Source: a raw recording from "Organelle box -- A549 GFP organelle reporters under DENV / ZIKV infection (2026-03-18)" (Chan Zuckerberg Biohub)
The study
Live A549 human lung adenocarcinoma cells, each well carrying one GFP-tagged organelle marker, were imaged in 3D on a spinning-disk confocal every 6 hours in two uninfected wells, one Dengue-virus-infected well and one Zika-virus-infected well.

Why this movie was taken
It is one of 17 uninfected control fields (wells A4 and B4) for the ATG101 marker; this one is from well B4. Nobody chose it for what it shows, and it may be uneventful. Left panel: GFP-tagged ATG101, a marker for autophagosome formation sites, as a maximum projection that may not span the cells' whole depth; gamma 0.7, fixed contrast, brightest parts can saturate. Right panel: the same field in label-free phase, reconstructed from brightfield, one plane. No nuclear or membrane channel is shown. Scale 0.353 µm per pixel. Only 4 frames, at 0, 6, 12 and 18 h after the first; cells can move, divide or detach unseen between them. There is no correction for bleaching, drift or focus. Fields of one well may overlap and are not independent replicates.

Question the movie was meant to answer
Without virus, how do the distribution and brightness of the ATG101 signal, and the shape and number of the cells, compare across 18 h, as a reference for the infected wells?

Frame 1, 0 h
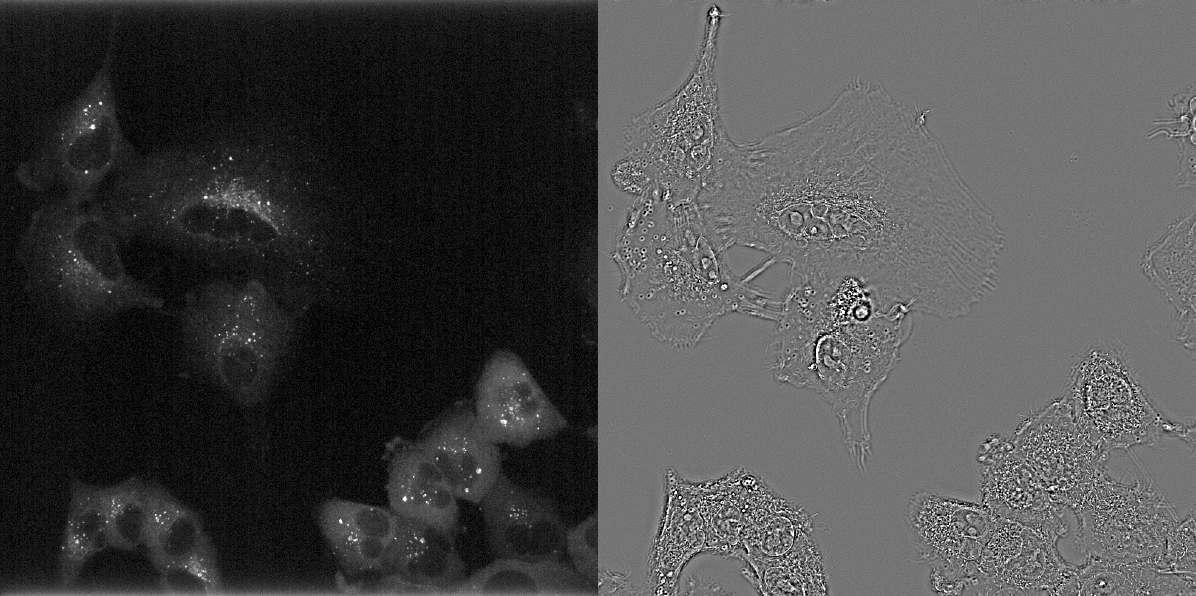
These uninfected A549 cells are running the early autophagy machinery at what is probably a basal level. From other work, ATG101 binds and stabilises ATG13 in the ULK1 complex with FIP200. Nutrient-activated mTORC1 restrains this complex; when restraint eases, it gathers at ER-associated sites, helps start a phagophore, then disperses. Tagged ATG101 should therefore divide between a diffuse cytosolic pool and short-lived puncta. Dengue and Zika viruses remodel the ER and manipulate autophagy, so this field shows how the marker and cells vary without virus.

Both pools are present now: ATG101 fills the cytoplasm, is lower in the nuclei, and forms puncta in most cells, often clustered beside the nucleus. The very broad, flat cell has a dense juxtanuclear cluster plus fine scattered dots, while compact cells in the lower group carry fewer, larger spots over a stronger diffuse signal. Differences in expression or cell thickness could explain that contrast. The largest spots may be clustered initiation sites, but aggregates or lysosomal autofluorescence are possible, and puncta number alone cannot give autophagic flux.

The cells are attached in sparse islands, with spread lamellae and tapered processes and ample free space. One cell in the upper group contains a coarse, vacuole-like granular patch, perhaps debris or an early sign of stress.

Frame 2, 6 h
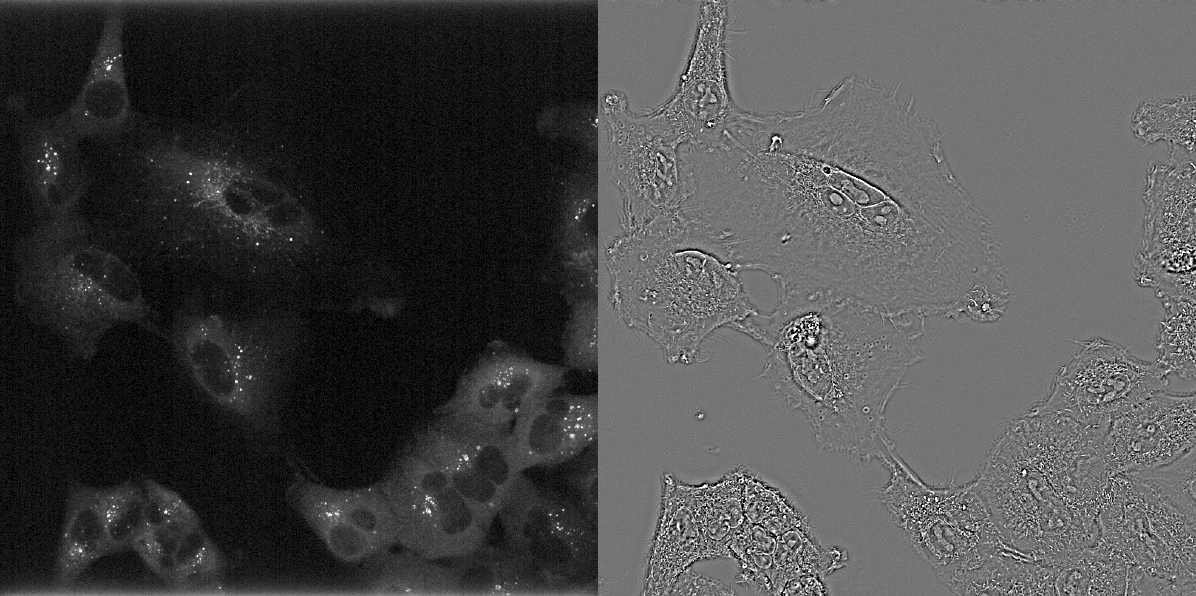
The uninfected cells are still spreading and rearranging, while ATG101 keeps its basal pattern of a diffuse cytosolic pool plus juxtanuclear puncta. In the lower-right group, cells have flattened into a more continuous sheet, but their initiation machinery looks much the same: the puncta keep their size (median about 1 µm² at both times) and still sit mostly beside the nuclei. Initiation puncta typically last minutes (about 3 min for ATG13, PMC7138195), so these are probably new assemblies rather than the same ones moved, though long-lived aggregates could persist. Across the field, diffuse signal and puncta per cell area are also similar, giving no sign of a field-wide autophagy response.

The broad flat cell holds at least three nuclear compartments pressed together, so it is probably multinucleate or has a deeply lobed nucleus. The compartments have shifted, and the puncta that lay along one flank now wrap around one end of the group, probably following reorganised perinuclear ER and microtubules. The cell with the granular patch keeps it but has spread wider and reached the lower group with a thin tether, which argues against progressive death. Along the left edge, two cells now occupy the area where one was prominent; division or migration could explain this, and the gap hides which. More cells also occupy the right edge.

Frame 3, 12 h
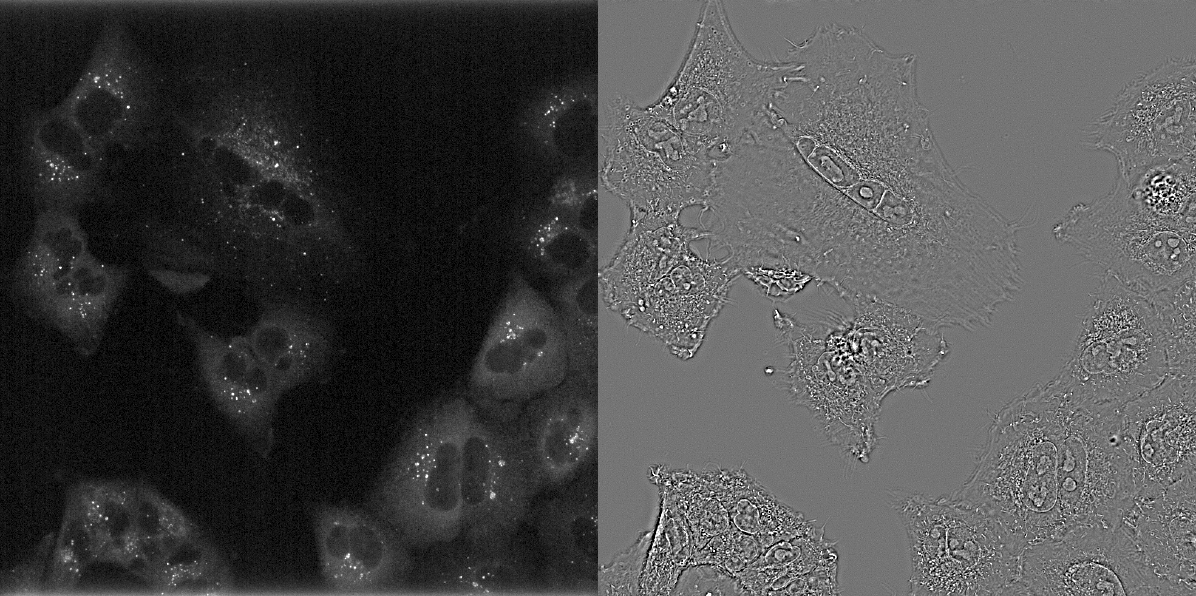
The uninfected cells keep migrating and renewing contacts while ATG101 stays in its basal two-pool state: diffuse cytosol, dark nuclei, and puncta beside nuclei, without a clear field-wide rise. The lower-right group has loosened: its uppermost cell has drawn away from the central pair, though thin lamellae still join them, and it has a juxtanuclear cluster as before. Two neighbouring elongated nuclei there lie side by side, with puncta on their outer flanks, so initiation sites probably follow each cell's perinuclear ER as nuclei shift.

The central cell with the granular patch has lost its tether to the lower group, and two cells now seem to be pressed together in its place. A seam in the ATG101 signal separates a lower cell with two nuclear shadows from an upper one with a large and a small shadow, and each has its own puncta. Only one nucleus was seen here at 6 h, so division in the gap is likely, although a neighbour could have moved in. The patch lies over the junction, and both cells remain attached, again arguing against progressive death. The broad cell's compartments have lined up in a row, with a small extra one at one end that could be a micronucleus or a lobe, and its puncta have begun to spread over a wider area.

A small body nearby has diffuse signal but no obvious puncta, perhaps a cell fragment. More cells occupy the right edge, which migration or division could explain.

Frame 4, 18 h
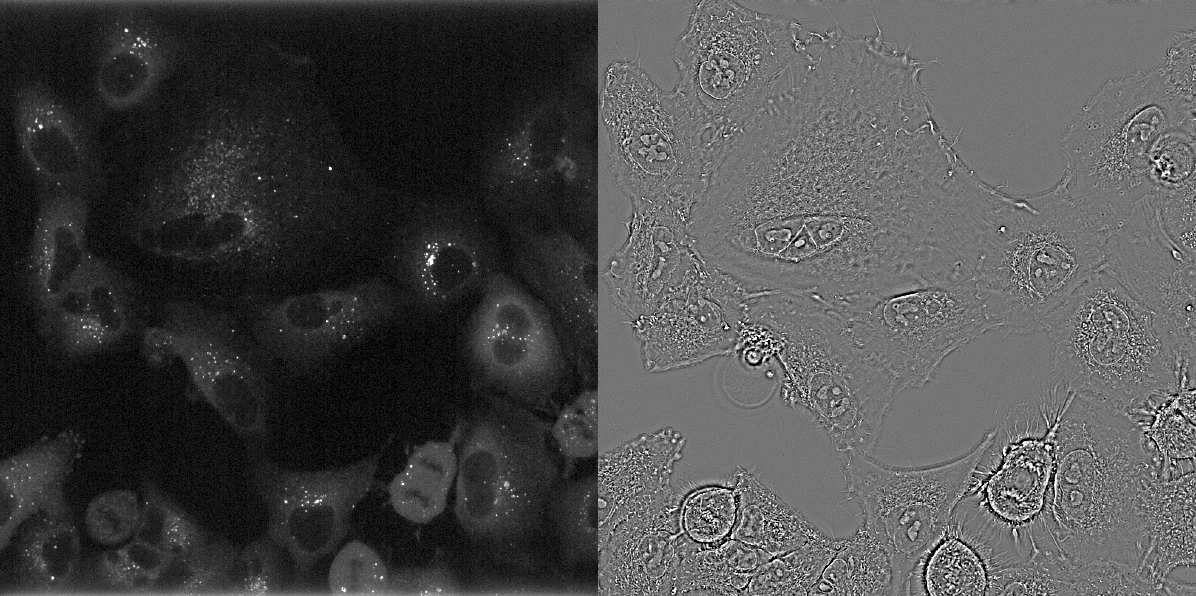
The uninfected culture is proliferating: in the lower-right group, a rounded cell on retraction fibres is in late anaphase or early telophase. Its two parallel dark bars, about 13 µm apart, are separated chromosome sets excluding ATG101, while the diffuse pool fills the space between them because the nuclear envelope has broken down. It still carries a dozen or more puncta, mostly small, about as many as several spread neighbours. Two more rounded cells are probably at earlier mitotic stages: one cut by the field edge has a single faint bar like a metaphase plate and few puncta, and one in the lower-left group has an irregular central dark zone and no clear puncta. A fourth, at the right edge, keeps many puncta and cannot be staged. One study finds autophagosome initiation repressed in mitosis by CDK1 (PMC7138195), another that CDK1 phosphorylation of ULK1 and ATG13 promotes mitotic autophagy (PMC7282624); these few cells cannot decide, and rounding alone can brighten the diffuse signal.

The paired cells at the centre have separated, confirming two cells rather than one with a lobed nucleus. The lower one apparently carries the coarse patch, with its round refractile inclusion, at one end, so this material has persisted through the rearrangement.

Spread cells keep basal juxtanuclear puncta, with a strong cluster in one cell newly bridging toward the right-hand group. The broad cell's nuclei have shifted again, leaving a more diffuse cloud of fine puncta. Over 18 h, cells have become more numerous and connected, while puncta per cell area and mean ATG101 signal have stayed nearly level.

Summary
ATG101 stabilises ATG13 in the ULK1 complex (PMC3330011), which, from other work, is restrained by mTORC1 and gathers briefly at ER-associated sites to start phagophores. In these uninfected A549 cells, the marker kept two pools throughout: diffuse cytosol, low in interphase nuclei, and puncta mostly beside nuclei. At 0 h, sparse islands of attached cells carried puncta that varied in size and number. By 6 h, the lower-right group had spread into a flatter sheet with puncta of unchanged size. By 12 h, that group had loosened, two cells lay pressed together where the central cell had been, probably after a division, and more cells occupied the right edge. At 18 h, the central pair had separated and cells bridged former gaps. One rounded cell was in late anaphase or early telophase, its separated chromosomes excluding ATG101, and at least two other rounded cells were probably in earlier mitosis. The puncta probably turned over between frames and re-formed near each cell's perinuclear ER, but six-hour gaps hide this. The system looks like basal autophagy initiation in a growing, migrating culture.

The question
Largely answered for this field. ATG101 stayed diffuse plus juxtanuclear in all four frames. Detected puncta rose from about 270 to 430, but only in step with cell area: roughly 12–14 per 1000 µm² of cell-covered area at every time, and mean signal over that area changed by less than about 10%. Individual cells varied more than the field did over time: the broad cell's cluster became a diffuse cloud between 0 and 18 h, and some rounded cells at 18 h looked diffusely bright, which thickness alone could cause. Cell shape shifted from separated islands (0 h) to more connected, spread cells plus four rounded ones (18 h), and cover grew from about half to about four-fifths of the field, counting a thin margin around cells. Cell number rose from roughly 19 to 27 by eye, including cells cut by the edge, but division and entry from the edges cannot be separated. Rounded cells also appear singly at earlier times in other uninfected fields, so the four at 18 h need not mean a synchronous wave. Bleaching and focus are uncorrected, and this is one field, so it does not measure flux.

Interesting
First, the broad flat cell has at least three nuclear compartments throughout, and its fine ATG101 puncta dispersed steadily: the area holding half of its clustered signal grew from about 190 to 430 µm² between 0 and 18 h, without loss of puncta. It may be a polyploid or senescent-like cell with altered ER and microtubule organisation; flattened, multinucleate A549 giants are known after staurosporine (PMC6199859), and similar broad cells occur in another uninfected field. I am confident of the dispersal and moderately confident of multinucleation. DNA, lamin, ER and tubulin labels, with senescence markers, would test this.

Second, coarse granular patches persist while their hosts stay attached: one in the central cell at 0–12 h, which apparently ends up on the lower cell of the separated pair at 18 h, and similar ones at the right edge at 6, 12 and 18 h. They could be engulfed cell corpses, large vacuoles or adhering debris; persistence for many hours makes passing debris less likely, but I have low confidence in engulfment. A membrane dye, LAMP1 and LC3 labels, z-sections and frequent imaging would distinguish these.

Third, rounded cells at 18 h differ in puncta: the anaphase cell keeps a dozen or more, a probable prometaphase cell has none that stand out, and a metaphase-like cell cut by the edge has few. Initiation sites might be lost early in mitosis and return late, but confidence is low with one cell per stage, and published work disagrees on whether CDK1 represses (PMC7138195) or promotes (PMC7282624) mitotic autophagy. Imaging ATG101 with a chromatin marker every few minutes through many divisions, together with WIPI2 as a second short-lived initiation marker, would test it.

